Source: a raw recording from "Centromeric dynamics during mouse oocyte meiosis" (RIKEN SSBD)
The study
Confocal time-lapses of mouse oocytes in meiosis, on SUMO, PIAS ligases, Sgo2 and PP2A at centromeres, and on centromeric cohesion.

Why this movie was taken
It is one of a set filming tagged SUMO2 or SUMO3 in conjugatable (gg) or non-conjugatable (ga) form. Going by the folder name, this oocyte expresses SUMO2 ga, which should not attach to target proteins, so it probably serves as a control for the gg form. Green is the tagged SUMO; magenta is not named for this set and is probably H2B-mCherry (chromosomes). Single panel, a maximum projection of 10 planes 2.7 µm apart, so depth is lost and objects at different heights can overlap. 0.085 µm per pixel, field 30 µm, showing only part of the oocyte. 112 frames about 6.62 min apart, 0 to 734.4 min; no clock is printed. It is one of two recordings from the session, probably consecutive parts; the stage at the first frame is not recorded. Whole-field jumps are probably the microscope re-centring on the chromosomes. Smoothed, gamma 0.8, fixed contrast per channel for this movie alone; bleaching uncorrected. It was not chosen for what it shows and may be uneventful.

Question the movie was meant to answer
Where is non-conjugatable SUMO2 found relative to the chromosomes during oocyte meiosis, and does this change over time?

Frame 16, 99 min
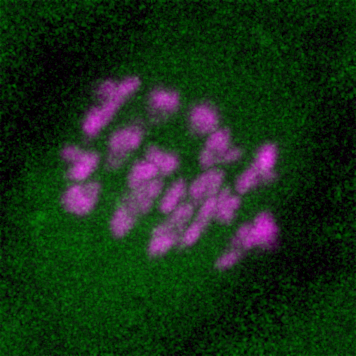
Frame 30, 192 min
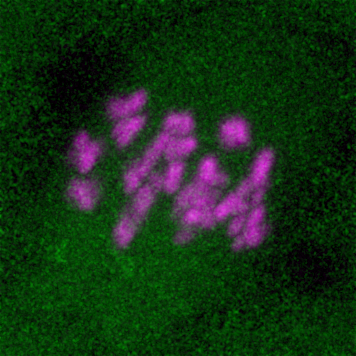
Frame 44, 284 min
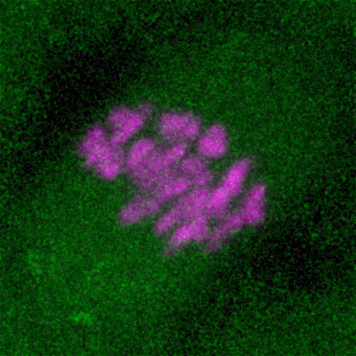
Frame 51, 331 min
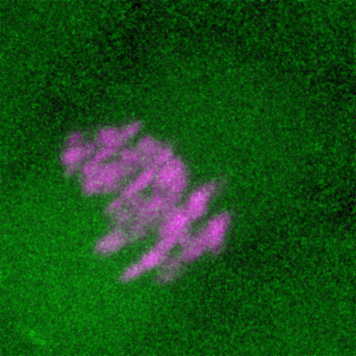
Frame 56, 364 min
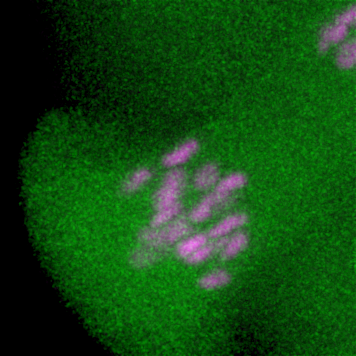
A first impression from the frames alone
Non-conjugatable SUMO2 gathers in discrete patches at the probable meiosis I spindle poles. Frames: faint patches recur at both ends of the axis from about 86 to 192 min. They become distinct at the cortical end at 205-225 and 271-311 min, with two about 6 µm apart along an arc. They keep their distance as the assembly shifts and are lost at anaphase onset. Knowledge: mouse oocyte spindle poles hold several microtubule-organizing centres, and SUMO can bind SUMO-interacting motifs without conjugation. Inference: an acentrosomal pole component binds or traps free SUMO2. For a control expected to be featureless this matters, because polar SUMO signal in the gg form could not be read as conjugation. The notes report similar patches in a second ga oocyte.

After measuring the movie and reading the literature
Unlinkable SUMO2 forms spots at probable spindle ends
In two of four mouse eggs filmed, a version of the small protein SUMO2 meant to be unable to attach to other proteins collects in a few faint, lasting spots near the ends of the probable spindle; the spots' identity and cause were not tested.

What decides the interpretation is missing: no pole marker, tag-alone control or SUMO binding mutant was filmed. What can be tested is whether the spots exist and where.

Mouse oocytes build the meiosis I spindle from several microtubule-organising centres that fragment and regroup into two poles (PMC4501430). Here SUMO2 meant to be non-conjugatable fills the spindle-shaped region diffusely, with extra spots at its ends.

The spots pass two strict tests. Of 71 blobs, 87% lie nearer the axis than the plate direction, against 58% for random eligible positions; 82% recur at the same place in a neighbouring frame, against 50% when moved sideways at the same end (both p 0.0025). They have almost no chromosome-channel signal. The selected spots are 1.45-1.95 times their surroundings.

Two of four SUMO2 ga oocytes pass: this one and L1 (96% vs 68%; 73% vs 48%; both p 0.0025). L3 fails the persistence test (p 0.76), though averages hint at spots at one end. L4 fails both. Neither SUMO3 oocyte passes (L8 persistence p 0.057). Synthetic 2x spots were recovered in 43 of 63 trials here but only 2/75 to 15/60 elsewhere, so the failures do not establish absence or specificity. SUMO2 gg was not opened.

Other measurements also went against the first reading. Bright blobs far outnumber dark ones even in movies without the pattern, so that comparison proves nothing and some hits are noise. The two main foci come from 9.4 to about 5 um apart, but the trend is not significant (p 0.10). Disappearance at anaphase is not shown: a spot lasts to frame 54, then the green brightens and the field shifts.

Maximum projection and clipping can create bright specks and hide depth; they do not readily explain repeated positions at both ends. Averaging did not create the finding here or in L1, where single frames show it, but L3's hint rests on it.

Pole material is the likeliest identity (inference). Non-covalent SUMO binding, tag behaviour, aggregates and residual conjugation remain open; the construct is known only from a folder name. The nearest paper I opened, PMC6721559, puts SUMO1 at poles and SUMO2/3 at chromosomes. I found no report of non-conjugatable SUMO2 at oocyte poles in nine searches, but the probable source paper was not readable. If confirmed with Cep192 or pericentrin and a tag-alone control, polar SUMO2 signal would not by itself prove conjugation.

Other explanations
1. Vesicles, aggregates or autofluorescent granules gathered near the poles: for, irregular patches and a weak channel; against, recurring polar position in two oocytes; about 25%. 2. The fluorescent tag is held at pole material: no tag-alone movie, about 20% (overlaps with pole localisation). 3. Residual conjugation, or the construct is not as the folder name says: about 10%. 4. Noise, clipping or projection: explains the bright/dark asymmetry and some single hits, but not the polar position and same-end persistence in main and L1; about 5% as the whole cause. 5. Chromosome bleed-through: against, no magenta counterpart.

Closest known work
Nearest opened: PMC6721559 (passages), a review placing SUMO1 at spindle poles and SUMO2/3 at chromosomes and kinetochores, and listing polar PLK1 in mouse oocytes as SUMO1-modified (Feitosa 2018, not opened). Same: SUMO at mouse oocyte poles. Left as new, if the spots are poles: SUMO2, in a form meant not to conjugate. PMC4616058 (passages): SENP3, a SUMO-2/3 protease, closely associated with gamma-tubulin; a possible tether; SUMO-2/3 described at centromeres. PMC11496499 (passages): Aurora-B with SUMO-2/3 in oocytes; no non-conjugatable form in passages read. PMC4501430 (passages): MTOC behaviour, no SUMO in passages read. PMC9194678 (passages): SUMO and PML bodies in oocytes; no polar SUMO2 in passages read. PMC8206635 (passages): review, no polar SUMO2 in passages read. Not opened: PMC12077520 (SUMO2/3 groove mutants), PMC6679583 and PMC5222697 (C. elegans oocytes).

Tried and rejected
Dark-blob control as evidence: rejected, it is equally one-sided in movies without the pattern. Full angle randomisation: too lenient; it also gave L3 p 0.04 and L8 p 0.002, replaced by the same-end null. L3 as a replicate: not upheld. SUMO3 negatives as specificity: rejected, poor sensitivity; broad synthetic 1.6x patches gave 2-5% outside main against 70% in main, compact ones are listed above. Pole focusing: not significant. Loss at anaphase: not separable from brightening and field shift. Duplicate frames: none; red and blue are the same signal.

